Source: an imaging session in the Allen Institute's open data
# A small eye movement changes which somatostatin cells answer a picture

A mouse is looking at a photograph it knows well, flashed over and over. In its visual cortex one inhibitory neuron answers every flash while another, about 200 micrometres away, stays nearly silent. Then the eye jumps sideways by several degrees. On the next flash of the same photograph, the two cells have traded places.

Both are somatostatin (Sst) interneurons, a class often described as pooling activity over a wide area and returning a broad blanket of inhibition. The eight Sst cells followed here were more particular than that. The picture and the direction of gaze together shaped which of them responded. Running set how strongly, by nearly the same factor in all. How soon depended on the picture and on whether it had just changed. Beside them lay one patch of labelled fibres that, unlike the cell bodies, grew active when a picture failed to appear.

## The circuit and the experiment

Other work has established the outline of the circuit. Sst cells in the upper cortex are excited by pyramidal neurons and inhibit those neurons' dendrites in return. They gather input across a wide stretch of cortex and have been proposed to suppress responses to large stimuli (Adesnik and colleagues, 2012). Their excitatory synapses start weak and strengthen with repeated use, so their inhibition tends to come late (Stachniak and colleagues, 2023). They inhibit a second class of interneuron, the VIP cells, and are inhibited by them.

This session comes from one four-month-old male mouse in the Allen Brain Observatory. The cells lay 275 micrometres deep in primary visual cortex, around the lower part of layer 2/3. They carried the calcium indicator GCaMP6f and were imaged 31 times a second. Responses are given as percentage brightening, an indirect measure of firing.

The mouse was head-fixed and free to run. For an hour, one of eight photographs appeared for 250 milliseconds, followed by 500 milliseconds of grey. Now and then the photograph changed, and a prompt lick earned water. Occasionally a flash was left out. The mouse had seen these images in 12 earlier sessions. Five minutes of grey screen came before and after the task, and ten showings of a 30-second film ended the session.

The mouse was an impulsive performer. It caught 58 of 124 changes in the first 46 minutes, then quit and caught none of the remaining 78. While working, it licked to 48% of changes and to 26% of similarly timed repeats, but also to 8 of 17 sham changes. The session therefore says more about seeing than about deciding.

## Gaze selects the active cells

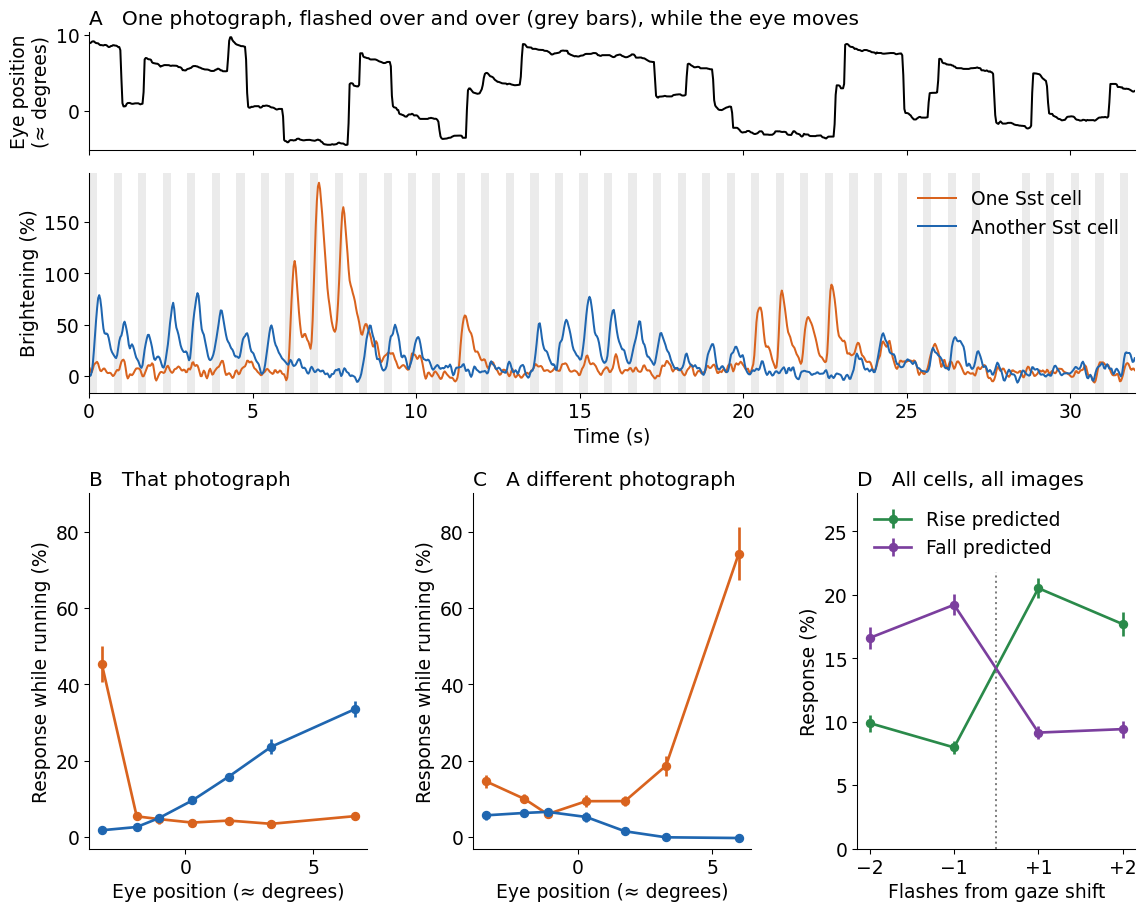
The eye made about 600 quick sideways jumps during the task, typically of about 4 degrees. (Angles are estimated from the size of the eye and are approximate.) Jumps came 15 times a minute during running and almost never at rest.

The figure follows the two most striking cells. For one photograph, the orange cell brightened by 45% when the eye was near one end of its range, and by only 6% when the eye was about a degree and a half further along. The blue cell did the reverse, climbing from 2% to 34% across the ten-degree range. For another photograph the orange cell preferred the opposite end, where it reached 74%. So the cell had no favourite eye position. It responded to particular combinations of picture and gaze.

This reshuffled the cells' apparent preferences. With the eye in the same position, a cell's profile of responses to the eight images repeated well across separate trials, with an average correlation of 0.88. Between positions about 8 degrees apart the correlation was only 0.38. Three cells kept essentially nothing of their profile, while two hardly changed. Averaged over all images, the group's response stayed near 8% at both positions, but for a single image it could double or halve. Gaze changed both which cells responded and how much Sst activity a picture evoked.

On trials kept aside for testing, image identity predicted 16% of the flash-to-flash variation in a cell's response. Adding running, pupil size and slow drift raised this to 26%. Adding where the eye sat on each image raised it to 36%. All eight cells gained, although three supplied most of the gain. Eye positions borrowed from other moments added nothing, and movement of the brain next to nothing.

The switch was immediate (panel D). For a typical cell, its behaviour on other trials predicted a clear rise or fall after a quarter of gaze shifts or fewer. Where a rise was predicted, the response went from 8% to 21% between one flash and the next. Where a fall was predicted, it went from 19% to 9%. Drift cannot act that quickly, and arousal should not push neighbours in opposite directions. Nor were the cells reporting the movement itself: on a grey screen, 159 eye jumps changed no cell's average brightness by more than 0.6%.

The probable mechanism is simple. Moving the eye slides different edges and textures over the inputs that feed each cell. The surprise is how little sliding it takes. A cell that pooled evenly over a large region should barely notice. These cells may each be dominated by a select group of pyramidal neurons, with firing threshold and the indicator sharpening the contrast. Other work has found that some Sst cells are sensitive to how well a stimulus is centred, although over larger distances (Dipoppa and colleagues, 2018).

## The film confirms the gaze effect and drives some cells harder

The closing film gave an independent test. A cell's activity in one showing could be predicted from the other nine, which accounted for 47% of its variation on average. Favouring the showings in which the eye had been in a similar place at that moment raised the figure to 60%, and all eight cells improved. Matching running speed or pupil size gave no improvement. About a quarter of what looked like unreliability was the mouse looking somewhere else.

The film also drove most cells harder than the photographs did. Seven of eight reached higher peaks than during running late in the task, three of them five to six times higher. One cell whose peaks had been about 50% reached about 300%. These three had responded more strongly earlier in the hour, however, and their largest film responses were only about twice their largest responses to any flash.

The familiar flashes thus left much of some cells' range unused. Continuous motion may keep pyramidal cells firing long enough for their synapses onto Sst cells to strengthen fully. That is a guess, because the film also differed in content, and the mouse ran faster and had a wider pupil during it.

## Running multiplies the response but adds little by itself

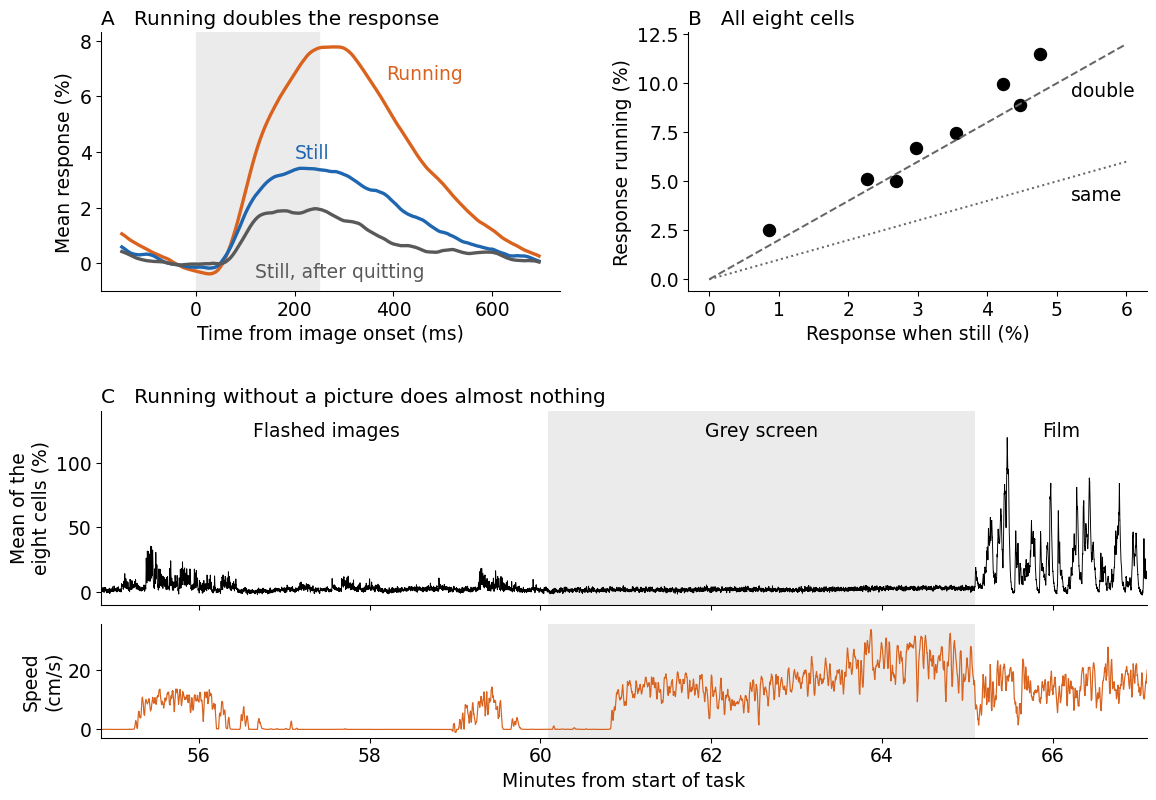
While the mouse was working, the average flash response was 3.2% when it stood still and 7.1% when it ran. Every cell was amplified, by 1.9 to 2.9 times. The factor remained 1.7 to 2.7 after allowing for gaze, pupil size and time in the session. Much of the increase was already present at a slow walk.

A wide pupil went with larger responses in most cells while the mouse was still, but had no consistent effect once it ran. Responses at rest dwindled through the hour, from 4.5% in the first 15 minutes to 2.2% in the last 15 minutes of work and 1.7% after the mouse quit. Yet when it ran after quitting they averaged 7.3%, as large as while it worked. These cells did not need the animal to be working for water in order to respond fully.

They did need a picture. On the grey screen after the task, the mouse went from rest to 14 centimetres a second and its pupil widened by 38%. The cells brightened by just 0.4% on average. Running during the opening grey period added 0.7%.

An early account of locomotion held that it excites VIP cells, which silence Sst cells. Later work showed that running increases Sst responses when there is something large to see (Pakan and colleagues, 2016; Dipoppa and colleagues, 2018), and this session agrees. The latter study also found that running raised Sst activity on a grey screen, which was barely true here. Most likely running amplifies the excitation that a picture sends these cells. They need not be silent without one: two dimmed to about 7% below their grey-screen level between peaks in the film, so they may have been firing steadily on grey.

## The picture sets the timing

Averaged over gaze, the cells looked broadly tuned. The typical cell responded detectably to seven of the eight images. They also shared a gap: one photograph produced an average response of only 0.7%, against 5 to 7% for the six most effective.

For a repeated image, the group reached half its peak 111 milliseconds after the screen lit. Seven cells did so between 95 and 121 milliseconds. The eighth, which was also the most selective, took about 155. The images differed more than most of the cells did. The fastest brought the group to half its peak in 88 milliseconds and the slowest in 162, although both ended in responses of about the same size. This difference held in separate halves of the trials. Running had a smaller effect, putting the half peak about 20 milliseconds later because it enlarged the late part of the response most.

The delay of Sst activity is therefore not a fixed property of the cells. Probably some pictures evoke a sharp opening volley in the surrounding pyramidal population, while others build their drive gradually.

## A changed image recruits the cells late

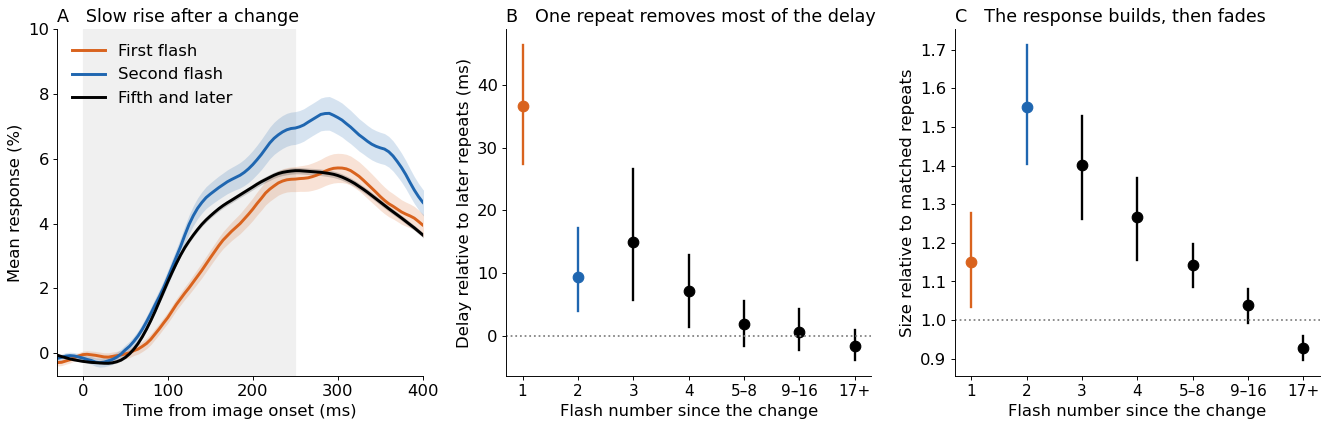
When the photograph changed, the response took 37 milliseconds longer to reach half its peak than it did for later repeats of the same photograph (95% interval, 27 to 46). The lag appeared in all eight cells and for all eight images. On the next two flashes it was only 9 to 15 milliseconds.

Between 70 and 140 milliseconds, activity was only two thirds of that for repeats at matching gaze and behavioural state. This shortfall came almost entirely from the second half of the task, although the lag was the same in both halves. By 250 to 350 milliseconds the response had caught up with the average repeat (panel A) and was about a quarter larger than the matched ones.

The lag did not follow the mouse's choice. It was about 40 milliseconds both for changes the mouse caught and for those it missed while still working. It came well before the lick, typically at 450 milliseconds, and was present both at rest and during running. Surprise alone did not produce it either, since the image that followed an omitted flash was nearly on time. A gaze shift between flashes, which makes an old picture slightly new to the retina, produced no measurable lag.

The outgoing picture mattered too. After either of the two images that drove the cells least, the early response to the new image was only 14% of normal. After the other six it was 86%. This comparison was an afterthought and has exceptions: one strong image also left a weak start, and the time to half peak was equally late in both groups.

One reading is that each flash primes the synapses it uses, so that a repeat finds them ready and a new picture must start afresh. The priming would have to survive both a gaze shift and the 1.25 seconds of grey around an omission, so a slower, broader memory in the network is at least as likely. Brief suppression by VIP cells could produce the same lag. Whatever the cause, a changed image may enjoy a few tens of milliseconds of reduced dendritic inhibition.

## The largest responses come just after the change

A simple change detector would respond most to the first flash. These cells responded most to the next few. Relative to later repeats at matching gaze and state, the first flash gave 1.15 times the response, the second 1.55, the third 1.40 and the fourth 1.27. The excess faded over roughly six seconds. All eight cells were above their usual level on the second flash, seven of them reliably. Without allowance for behaviour, the second to fourth flashes were all about a quarter larger than later ones.

Reward was not required, since the second flash gave 1.45 times the usual response after changes missed during the working period. The actual response was the same after catches and misses, about 8%. After a catch, though, the mouse slowed to drink. Counting that pause as ordinary rest raises the factor for catches to 1.92, and is why the second flash stands above the third in panel C. Once the mouse had quit, the boost was small and uncertain.

The rise and fall could reflect quick strengthening of the Sst cells' inputs, followed by slower adaptation of the pyramidal cells that supply them. Arousal around a reward may stand in for running. Familiar stimuli are known to recruit Sst cells, with cortical signs of recognition emerging only after the first presentation (Hayden and colleagues, 2021). This session had no unfamiliar photographs, so it cannot say whether the build-up was learned.

## One patch of fibres ramps up when a picture is left out

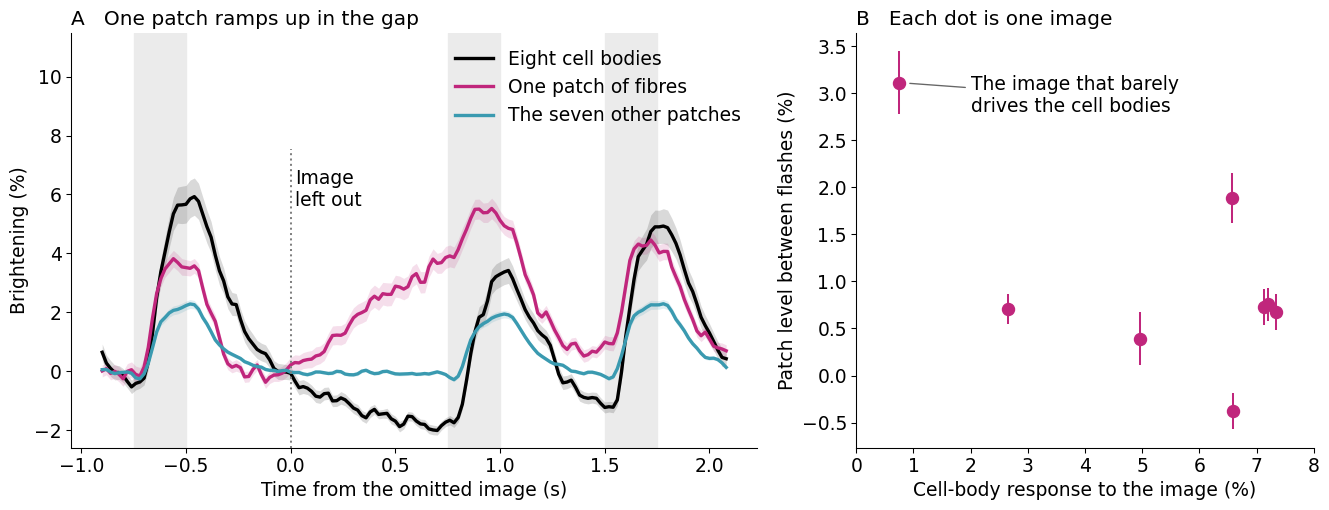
None of the eight cell bodies responded to the 173 omitted flashes. Their fluorescence decayed or stayed flat until the next image. The faint mesh of labelled fibres around seven of them was flat too.

The mesh around the eighth cell was different. It began to brighten at about the time the image was due and climbed steadily through the gap, gaining 3.4%. It rose on 77% of omissions, and did so early and late in the session. The cell body at its centre did not join in. Brain movement, running, pupil and gaze changes did not account for the ramp, and stray screen light could not, because the screen stayed grey.

The patch departed from the cell bodies in two more ways. It brightened by about 2.5% when the mouse ran in front of a grey screen. And between flashes it stayed highest, at 3.1% against an average of 0.7%, during the one photograph that barely drove the cell bodies. There was no smooth relation across the other seven images, and the patch also brightened with the cell bodies on ordinary flashes, as expected from a mixture of fibres.

Ramping through omissions of familiar images is a known signature of VIP cells (Garrett and colleagues, 2020). Here it appeared in tissue labelled as Sst. The source may be the branches of an unusual Sst cell, or of another cell type, since this mouse line also labels some fast-spiking interneurons (Hu and colleagues, 2013). The ramp need not signal expectation. Its high level during the ineffective photograph suggests a simpler guess: it belongs to a cell that running excites and the ordinary Sst cells hold down. The support is thin, since for a given image a weak flash response in the cell bodies barely predicted a brighter patch.

## What this adds up to

In this small piece of cortex, Sst activity carried fine visual detail, a shared gain tied to running, and a memory of the last few flashes. The main lesson is that even a head-fixed mouse viewing one repeated photograph keeps changing which inhibitory cells it uses, simply by moving its eyes.

These are eight cells in one mouse, probably biased towards the active ones. Their resting brightness drifted by up to about a third over the hour, most likely with focus, so the quick comparisons are firmer than the slow ones. Pyramidal and VIP cells were not recorded, and what this inhibition did to its targets remains an inference.

